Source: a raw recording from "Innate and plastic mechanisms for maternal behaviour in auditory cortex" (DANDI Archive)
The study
The authors image calcium in excitatory or inhibitory neurons of the auditory cortex of female mice while playing tones, recorded pup distress calls, and calls morphed to be faster or slower. They ask how much of the cortex's sensitivity to pup calls is innate, and how pup experience and oxytocin shape it.

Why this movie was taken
It is one of many recordings made to compare responses across call tempos, before and after co-housing with a mother and litter. This one is the baseline of a pup-naive virgin female (C57BL/6). Two-photon imaging in vivo, one grey panel; a calcium indicator (type not recorded) in inhibitory neurons, brighter as calcium rises with firing. During the recording, pup calls with altered inter-syllable intervals were played; the session label names call j8a, listed as a prototype. Sound times are not stored, so brightening cannot be tied to a particular call. The excerpt is raw frames 759-992 of 2020, 3.9 frames per second, 0 to 58.62 s. It has a centred 5-frame running mean (1.3 s), which blurs fast onsets, plus light spatial smoothing and fixed contrast. Motion and bleaching are not corrected; fine flicker is photon noise. Scale not recorded. The clip was not chosen for its content and may be uneventful.

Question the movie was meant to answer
Do inhibitory neurons in a naive female's auditory cortex change activity while tempo-morphed pup calls are played, and if so, which cells and how?

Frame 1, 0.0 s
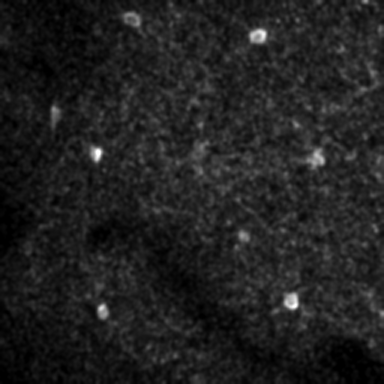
Inhibitory neurons in the auditory cortex of a pup-naive female are scattered through this plane, with about eight labelled cell bodies set in a faint mesh of their own and neighbouring cells' dendrites and axons. The spacing fits a minority population: the far more numerous excitatory neurons are present but unlabelled. Dark bands and patches are probably blood vessels or their shadows.

In auditory cortex generally, sound drives interneurons through thalamic and local excitatory input. The GABA they release limits how strongly and how long excitatory cells fire, which helps set sensitivity to the timing of syllables. Spikes open voltage-gated calcium channels, so the indicator brightens with firing, then fades over a second or so as calcium is cleared. The experiment asks whether calls with altered tempo engage these cells before any experience with pups.

At this moment the somata differ widely in brightness. Several are compact and bright, one is elongated and dim, and one small soma near the middle is weak. Two or three show a bright rim around a darker centre, as expected when the indicator stays out of the nucleus, which suggests healthy cells. One frame cannot separate firing from differences in indicator expression or focal depth, so this is the reference against which changes within each cell must be judged.

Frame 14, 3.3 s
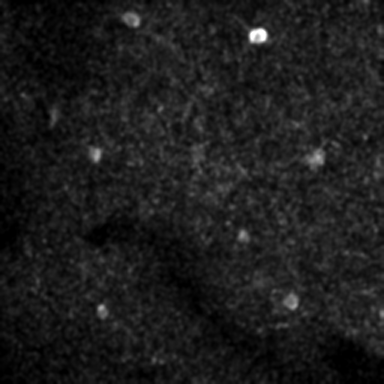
The inhibitory neurons are not acting as one unit: one soma gains calcium while several others lose it. The ring-shaped neuron near the upper edge, the brighter of the two rim-lit cells there, dips for about half a second, then brightens from about 1 s to some 1.4 times its starting level by 3 s. It keeps its dark nucleus, so its rise probably reflects a renewed or sustained bout of firing that brings calcium in faster than the cell clears it. Its dimmer neighbour at the upper edge changes little.

Over the same seconds, the compact soma on the left and the one at lower right fade to about half their starting brightness, mostly after 1.5 s, and the lower-left soma rises to about 1 s before fading too. A decline over about two seconds fits firing that has slowed or stopped while pumps and buffers clear calcium, so part of their brightness at the start was probably activity rather than expression alone. The surrounding neurites dim as well. The small soma near the middle barely changes.

These opposite changes argue against bleaching, though a slight depth shift could contribute, since fine processes near the right-hand soma also fade in and out. Whether a call drove any of this is unknown.

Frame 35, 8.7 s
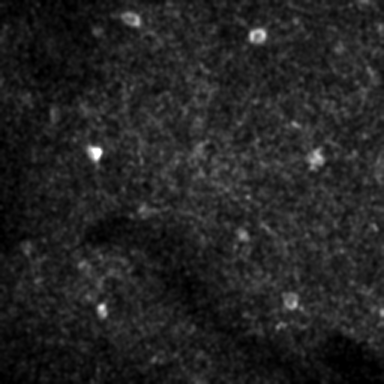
The left-hand inhibitory neuron fires in two apparent bouts. Its calcium is low until about 4 s, high at 5.1-6.1 s, falls by 7.7 s and is high again at 8.7 s. The refill shows that its earlier fade was a pause in activity, not bleaching. A faint soma at the edge of the dark vessel-like band emerges with the first bout, fades, then partly returns, and the small lower-left soma follows more weakly, most clearly at 8.7 s. These cells probably share an excitatory drive, which could be a call or a spontaneous change in cortical state.

The ring-shaped neuron runs the other way: it loses calcium from about 4 s while the left-hand cell fires, partly recovers near 7 s as that cell winds down, and falls again by 8.7 s. Inhibition or a different input could produce this. The upper-edge cell beside it gains slightly, and the lower-right soma stays low. At 8.7 s the surrounding neurites also brighten and faint profiles appear elsewhere, so the second bout may include wider network activity or a slight depth shift; the first is more local.

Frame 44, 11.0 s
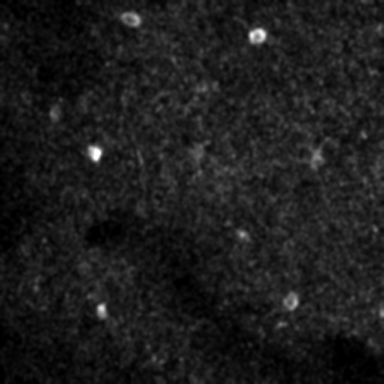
The network-wide part of the second bout subsides, while a few inhibitory neurons stay active or become more active. The right-hand multipolar neuron holds its calcium high to about 9.5 s, with several proximal dendrites visible, then loses it gradually, leaving a dim soma by 11.0 s. The surrounding neurites peak near 9.2 s and dim over the same period, and the soma at the vessel edge fades almost away. This fits a shared drive ending and pumps clearing calcium.

The left-hand neuron stays bright throughout, so it probably keeps firing after that drive has waned, and the lower-left soma peaks near 9.7 s before fading. The ring-shaped neuron keeps dimming to about 9.7 s, then gains calcium from about 10.2 s as the neuropil dims, so its rise is not simply spillover from neuropil. Its upper-edge neighbour changes little.

A small depth shift may contribute: the small central soma becomes more compact, the lower-right rim sharpens and a faint left-hand profile emerges. These changes alone are weak evidence of firing.

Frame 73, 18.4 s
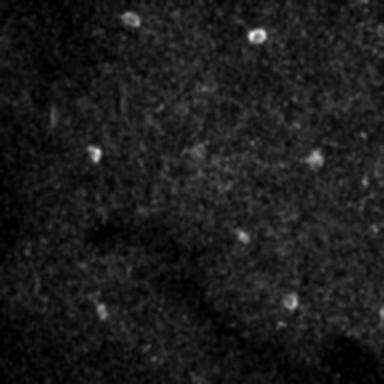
A second shared episode of activity probably runs through part of the inhibitory network, mainly from 12.8 to 14.8 s. The right-hand multipolar neuron regains calcium, roughly doubling from its low, and its dendrite stands out, while the dim central neuron brightens with its branches by 14.8 s. The surrounding neurites rise too, and the left-hand and lower-right somata peak near 14.8 s, as expected if common excitatory input reached several cells. A long, straight neurite shows only at about 13.3-14.8 s, from calcium entry or a brief focal shift.

The ring-shaped neuron runs the other way, fading as the neurites rise, to a low near 13.3 s. It then refills gradually, beginning while they are still bright and peaking by 17.4 s after they have dimmed. It also refilled after the previous bout, so it may be suppressed by other interneurons or driven by different input.

By 18.4 s the central neuron has faded, whereas the right-hand soma stays bright but loses its dendrite, so a depth change probably contributes. The upper-edge cell stays fairly steady.

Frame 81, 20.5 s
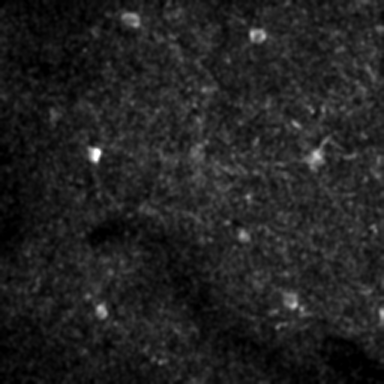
A third shared episode is starting. The left-hand inhibitory neuron gains calcium most strongly, reaching its highest for this interval at 20.2-20.5 s, so it probably fires a new bout. The right-hand multipolar neuron dips slightly near 19 s, then refills from about 19.5 s as its forked dendrite emerges. The surrounding neurites brighten together with short processes beneath the lower-right soma, whose own calcium barely changes. The dim central neuron, which joined the previous episode, stays weak.

The ring-shaped neuron again loses brightness, already by 19.2 s, before the others clearly rise.

Focal depth remains a rival, because dendrites appear and the small central soma changes outline as the neuropil rises. Two things favour calcium: the somata do not slide sideways, and the vessel interior stays equally dark while the neurites around it brighten, which sharpens its border. A purely axial movement could still add to the ring cell's fall. The left-hand neuron is firmer evidence of firing, because it stayed bright after the earlier second bout near 9 s ended.

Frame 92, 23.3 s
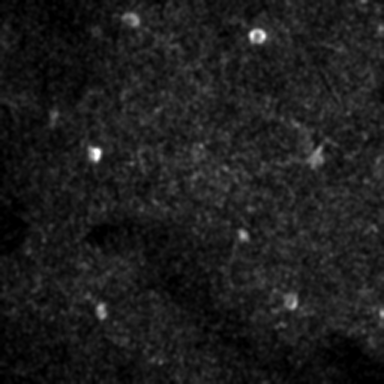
The third shared episode winds down, and the ring-shaped inhibitory neuron again brightens as it ends. Its cytoplasm gains calcium mainly between 21.0 and 22.0 s, then stays bright around a dark nucleus to 23.3 s. Meanwhile the right-hand multipolar neuron dims gradually, and the dim central neuron and surrounding neurites fade, as expected when common drive falls and pumps clear calcium. The left-hand neuron peaks near 21 s and stays very bright, dimming only slightly by the end, so it probably keeps firing beyond the shared episode, as it did before.

The ring cell has now repeatedly risen as the others subside, including in the first seconds. Release from inhibition by other interneurons could explain that, but a recurring depth shift remains a rival. The multipolar cell shows different dendrite segments in turn, the processes beneath the lower-right soma fade, and a thin dark line, possibly a capillary, appears nearby by 23.3 s. The repetition therefore strengthens the pattern without settling its cause, or linking it to a call.

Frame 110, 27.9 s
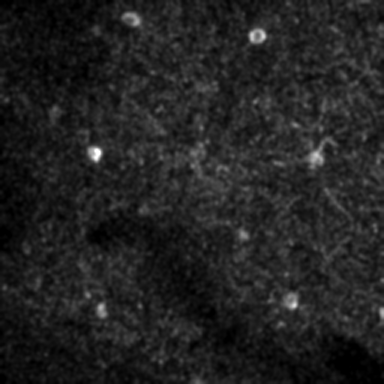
A fourth shared episode appears to build in the inhibitory network after a quiet spell of about three seconds. The surrounding neurites stay dim until about 26.4 s, then brighten quickly to about 27.1 s and hold that level to 27.9 s. The right-hand multipolar neuron's hooked dendrite emerges over the same period, and its soma gains modestly. Fine straight neurites appear below the multipolar cell from 26.4 s. Common excitatory drive could load these processes with calcium, but sharper dendrites with little somatic gain also fit a returning focal shift.

Not all firing waits for the neurites: the lower-right soma gains calcium by about a third from 24.6 s, during the quiet spell, and the multipolar and left-hand somata rise briefly near 25 s. The left-hand neuron dips at 26.1 s, then brightens again.

The ring-shaped neuron stays bright through the quiet spell and weakens from about 26.6 s, as the neurites rise. That coincidence permits inhibition by other interneurons but does not prove it.

The neurite episodes have so far recurred at uneven gaps of about 4-7 s, which could reflect sounds, slow cortical state changes or movement.

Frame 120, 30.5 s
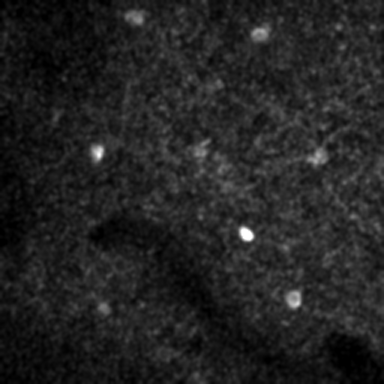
The small central inhibitory neuron, weak until now, switches abruptly to what is probably a strong burst of firing. Its soma stays dim to about 29.4 s, rises slightly by 29.7 s and clearly by 29.9 s, and is the brightest cell in the plane at 30.5 s, about four times its resting level, with no dark nucleus visible. Calcium entry through channels opened by a rapid train of spikes would fill so small a soma faster than pumps could empty it. The rise takes about as long as the running mean, so the true onset may have been almost a step.

The tissue moves at the same time: the somata shift together from about 29.7 s, the upper-edge and ring-shaped neurons lose their crisp rims, and the lower-left soma fades. Refocusing may add to the central cell's gain, but no neighbour changes comparably. In other work, movement itself raises activity in some auditory-cortex interneurons [PMC8058405], so movement could be the trigger as readily as a call.

The fourth shared episode continues in the neurites, which reach their brightest so far by 30.5 s, while the multipolar soma dims from about 29.9 s as the tissue shifts. The ring cell dims too; brighter neurites and the shift coincide, so inhibition and loss of focus cannot be separated here.

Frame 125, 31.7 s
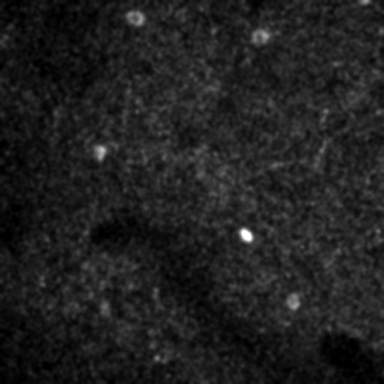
The small central inhibitory neuron holds its high calcium for most of this interval, then probably begins to clear it. Its soma is still at or above the top of the display range at 31.2 s, so its true peak is hidden, and the bright area narrows by 31.5-31.7 s. Calcium bound to the indicator outlasts the spikes, so the burst may already have ended, though some continued firing is possible.

Meanwhile the tissue moves through the focal plane. The multipolar neuron's soma gives way by 31.2 s to a thin process in the same place, probably one of its dendrites. The upper-edge and ring-shaped neurons regain dark nuclei, and another soma enters at the upper border. Dimming of the left-hand and lower-right neurons therefore cannot be read as reduced firing. The central cell's persistence through this shift favours real activity over refocusing, but the multipolar cell's earlier rises and falls now deserve less confidence as calcium signals.

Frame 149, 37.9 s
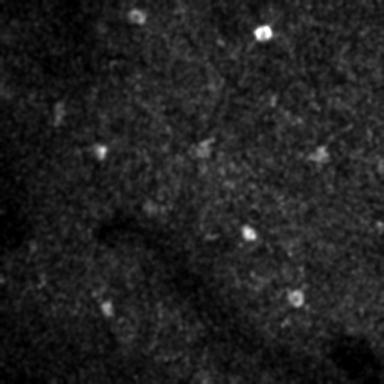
The ring-shaped inhibitory neuron probably enters its longest bout of firing so far, as strong as its first. Its calcium rises from about 32.3 s, fills most of the soma by 35.3 s and, after brief dips near 34 and 36.3 s, is still high at 37.9 s, so calcium entry must keep pace with clearance for several seconds. The small central neuron, in contrast, loses much of its calcium between 31.7 and 32.8 s, as expected once a burst ends. It then partly refills by 34.8 s and stays fairly bright, which suggests weaker renewed firing. The left-hand neuron peaks at about 34.8-35.8 s, then fades.

The imaged depth moves back toward its earlier plane, although the tissue still slides sideways to and fro: the multipolar and dim central somata re-emerge from about 34.8 s and the lower-left soma by 36.9 s, so their return is weak evidence of activity. The ring cell's rise starts before they reappear and outlasts their return, which favours real firing and shows that it does not need the multipolar cell to be quiet. The surrounding neurites stay dim through most of this bout, so the ring cell again is brightest when they are not.

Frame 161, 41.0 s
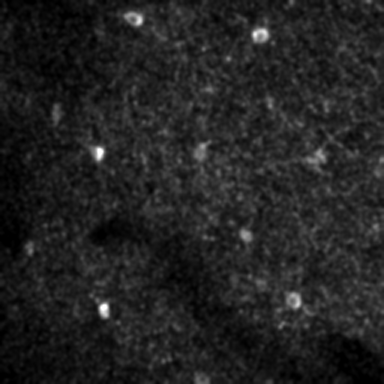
The inhibitory neurons swap roles again as another shared episode passes. The surrounding neurites brighten to a peak near 39.4 s, together with the dim central soma, which is bright only from about 39.4 to 40.4 s. The two cells that had been most active probably slow or stop firing as this happens. The ring-shaped neuron stays full to about 38.9 s, then loses calcium and regains its dark nucleus by 40.4-41.0 s, ending its long bout and again fading as the neurites peak. The small central neuron fades steadily from about 39 s, as expected when clearance outpaces entry.

Meanwhile the upper-edge neuron brightens from about 38 s to a peak near 40 s and the left-hand neuron gains gradually. The lower-left soma climbs slowly, then by about half again between 40.4 and 41.0 s, possibly a new bout of firing.

The tissue also drifts: all the somata shift together, the vessel-edge soma disappears and the multipolar cell's crossing dendrites emerge without a clear somatic gain. Focus may therefore contribute to both the gains and the losses. The staggered timing suggests that each cell's own activity contributes too, but neither a call nor mutual inhibition can be assigned as the cause.

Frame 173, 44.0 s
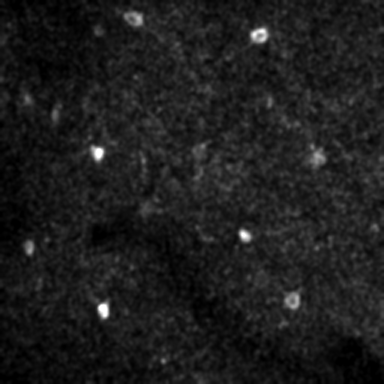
Several inhibitory neurons probably fire while the surrounding neurites fall quiet. The small central neuron stays dim to about 42.0 s, then gains calcium gradually to a clear high at 44.0 s. This climb is slower than its burst near 30 s, so spiking may be building more gradually. The ring-shaped neuron dips at 42.0-42.5 s, then refills its cytoplasm by 44.0 s around a dark nucleus, once more as the neurites dim. The left-hand neuron is fullest at about 42.5-43.5 s, and the lower-left soma reaches a strong, sustained high from 41.5 s, so calcium entry probably continues in both.

Because the neurites dim mainly after 42.0 s, spillover from them cannot explain these gains. A shift in depth could still contribute to some: the multipolar cell loses its crossing dendrites while its soma rounds out, the bottom-edge soma disappears, and faint profiles emerge near the vessel edge and upper left. The small central soma, however, keeps the same width and place as it brightens, and the lower-left soma holds its shape, so real calcium gains are more likely in these two. The staggered timing suggests separate inputs rather than one shared drive; none can be tied to a call.

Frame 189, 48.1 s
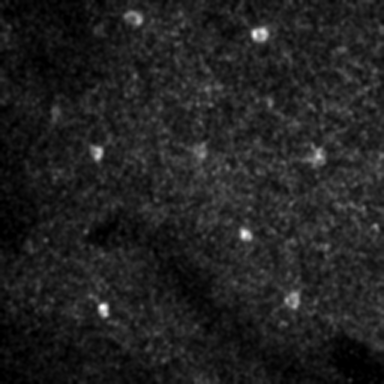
The small inhibitory neurons that had been active probably wind down, while a different part of the network starts to gain calcium. The small central neuron stays high to about 45.3 s, then fades from 46.1 s onward, and the lower-left soma declines more gradually. The left-hand neuron dips, partly recovers near 46.1 s, then fades, as expected if a brief renewed bout gives way to clearance.

The multipolar neuron gains modestly at about 45.3-46.8 s, with a dendrite running toward a small bright process at 46.1 s. The dim central neuron strengthens later, and by 48.1 s the neurites brighten widely, perhaps the start of another shared episode. The ring-shaped neuron stays bright to 47.4 s, apart from a dip near 46.1 s, then weakens as the neurites rise, repeating its earlier pattern.

Depth drift remains a rival: two left-edge profiles and the vessel-edge soma disappear. That makes the gradual fades insecure as evidence of reduced firing, and inhibition of the ring cell remains unproven.

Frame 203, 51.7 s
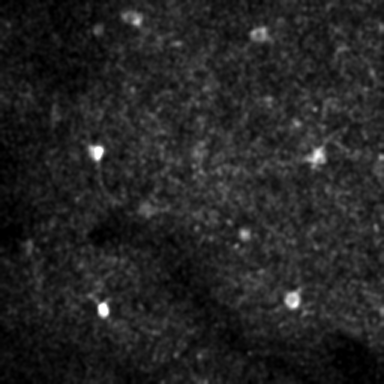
Several inhibitory neurons probably step up firing together, after the rise suspected at 48.1 s proved brief: the surrounding neurites dim by about 49.2 s and brighten again from about 50.7 s, strongly at 51.7 s. The left-hand neuron gains calcium from about 48.5 s and ends very bright, with a thin process, perhaps its axon or a dendrite, showing below it by 51.2 s. The lower-left soma refills from about 49 s, the multipolar soma gains by more than half, and the lower-right neuron climbs slowly and then sharply after 51 s to a bright ring. The left-hand and lower-left cells keep filling while the neurites dim and stay quiet, so spillover cannot explain their gains.

The small central neuron keeps fading, consistent with calcium clearance. The ring-shaped neuron recovers by 49.4 s, then dims from about 50 s and is weak by 51.7 s as the others and the neurites peak, repeating its opposite pattern.

Depth change may still contribute: the dim central soma loses definition, the vessel-edge soma returns and the multipolar cell's dendrites emerge. The cells hardly move sideways, though. The ring cell's fade remains uncertain evidence of inhibition.

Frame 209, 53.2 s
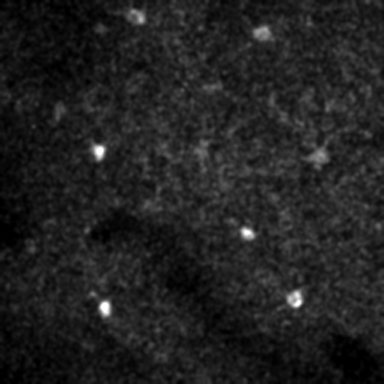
The shared activity crests and begins to wane. The left-hand, lower-right and multipolar neurons and the surrounding neurites are all at or near their highest at about 52.2 s, as expected if a common drive reached several cells. The multipolar soma then dims steadily and ends as a faint, diffuse body by 53.2 s, as expected if spiking slows and pumps clear its calcium. The left-hand and lower-left neurons begin to fall but stay bright with the lower-right one, so the network does not fall silent as a whole.

The small central inhibitory neuron takes the opposite course and probably resumes firing. Its soma stays weak to about 52.5 s, then fills quickly from 52.7 s to a clear high at 53.2 s, which fits calcium entry outpacing clearance.

The tissue weakens this contrast, because it slides sideways from about 52.3 s, just before the central cell's rise. The central soma changes from round to oblique as it brightens, the left-hand cell's thin process and the vessel-edge soma fade, and different dendrite segments appear near the multipolar cell. The ring-shaped neuron stays low, as expected from its opposite pattern while the neurites are still bright.

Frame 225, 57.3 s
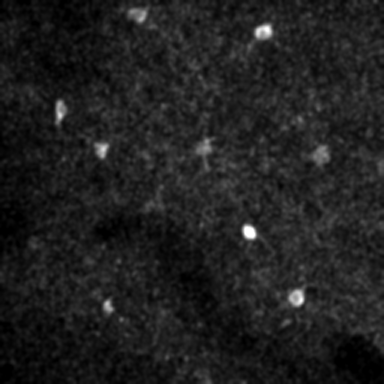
The small central inhibitory neuron enters a strong, sustained bout of firing. Its calcium saturates the display by 54.0 s and stays there through 57.3 s, so entry probably keeps pace with clearance for over three seconds. It outlasts changes in the surrounding profiles, which favours real activity over refocusing.

The lower-left neuron runs down: its soma dims mostly by 54.0-55.3 s while its short process stays visible, which favours calcium clearance over loss of focus. The left-hand neuron dips, partly recovers and weakens again, while the lower-right neuron remains fairly bright.

The surrounding neurites fall to about 54.3 s, then brighten to another peak at 55.3-55.8 s before fading. The dim central and multipolar somata re-emerge with that rise, so a brief shared drive is possible. The ring-shaped neuron stays low until the peak passes, then brightens at 56.3-57.3 s as the neurites dim, in keeping with its opposite pattern. The elongated left-edge neuron brightens at the same time, but the upper-edge cell changes outline and the multipolar cell loses its dendrites, so a depth shift may explain part of these gains. No call can be assigned.

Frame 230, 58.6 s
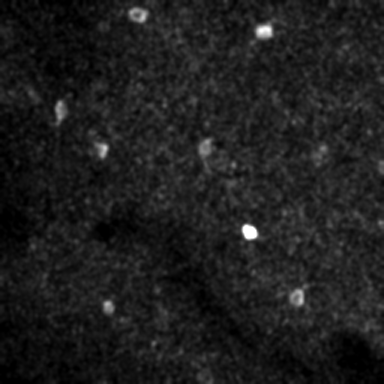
The small central inhibitory neuron is still in its long bout of probable firing when the clip ends. Its soma has now stayed saturated for more than four seconds, and its bright area broadens slightly by 58.1 s, so calcium entry still at least matches clearance. Its thin process fades by about 57.9-58.1 s while the soma does not, which fits a small depth shift better than the end of spiking.

The ring-shaped neuron also holds its late gain and its centre fills in, making real activity more likely there, whereas the elongated left-edge neuron dims again. The lower-right neuron fades steadily to a weaker ring and the multipolar soma breaks into faint patches. Slower firing could explain the first, but the upper-edge cell's sharpening nucleus shows that focus is changing too.

Across the minute, this naive female's interneurons changed activity mostly cell by cell, with the central neuron's two strong bouts the clearest evidence. Without sound times, neither can be called a response to a pup call.

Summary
In auditory cortex generally, inhibitory interneurons receive thalamic and local excitatory input and release GABA, which limits how strongly and how long excitatory cells fire. Here, about eight to ten of these neurons in a pup-naive female changed calcium over 58.6 s, with both shared and cell-specific activity. The surrounding neurites brightened in repeated episodes (clearest near 9, 13-15, 20.7, 27-31, 39.4, 48.4, 52.2 and 55.5 s), often with some of the somata. The left-hand neuron rose with several of them. The ring-shaped neuron tended to do the reverse: it brightened at 1-3 s, dimmed in most episodes, and had its longest rise at about 32-39 s while the neurites were mostly dim. The small central neuron, weak at 0 and 18.4 s, rose about fourfold near 30 s, dimmed, climbed again at 42-45 s, faded, then stayed saturated from 54.0 s to the end. The lower-left neuron held a long bout from about 41 to 53 s, with a partial dip near 48 s. Cells regained brightness after fading, so bleaching alone cannot explain the losses. Tissue drift after 29.7 s makes many smaller changes insecure.

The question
The movie answers this partly. At least two inhibitory neurons very probably changed activity. The small central cell is weak at 0.0 and 18.4 s, very bright at 31.7 s, moderate at 48.1 s and saturated at 58.6 s; between 42 and 44.5 s it doubles in brightness without changing width or place, so focus alone is unlikely. The lower-left cell's bout also came without a change in its shape. The ring-shaped neuron (1-3 and 32-39 s) and the left-hand neuron (4-9 s, 20 s) are likely further cases; the multipolar cell is doubtful across the shift near 31 s, where it gives way to a dendrite. Whether calls, or their tempo, caused any change is not answered, since sound times are missing. There is a hint of locking to trials: in five other recordings of this dataset the neurites brighten about every 10.2 s at nearly the same point of a 40-frame cycle. Here that cycle predicts about 0.8, 11, 21, 31.5, 42 and 52 s; some neurite peaks fall close, but others do not fit. Around these times the left-hand cell is brighter and the ring cell dimmer in about four of five cycles. This is weak evidence of a sound response, and says nothing about tempo.

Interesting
1. The central neuron's two strong rises both began near tissue shifts (29.7-30.5 and 52.7-53.2 s), so movement or arousal could drive it. Yet in another recording of this field, with pitch-shifted calls, the same cell had strong rises that began while the tissue was steady, so neither movement nor altered tempo seems required. The activity is fairly secure; its cause and cell type are guesses. A VIP cell is possible, although reports differ on whether movement is known to activate VIP cells in auditory cortex [PMC6751373, PMC8058405]. Track running, face and pupil, add a calcium-independent red label, and identify the cell by staining.

2. The ring-shaped neuron is dimmer when the neurites are bright, by about a quarter to a third in the first 29 s, with the same rim and nucleus in both states. It fell in the same way during neurite episodes in the other recording of this field. Confidence in the pattern is moderate; inhibition between interneurons is one explanation, and small axial movement is not excluded. Correct motion in three dimensions, then silence candidate presynaptic interneurons during recording.

3. The neurite episodes here come at uneven gaps of about 3-10 s, so a regular 6-7 s rhythm is not supported. Some may be trial-locked responses to sound and the rest spontaneous changes of cortical state or movement. Confidence is low with five or six cycles. Align the full recording to the sound log and pupil or movement traces, and compare with silent periods.

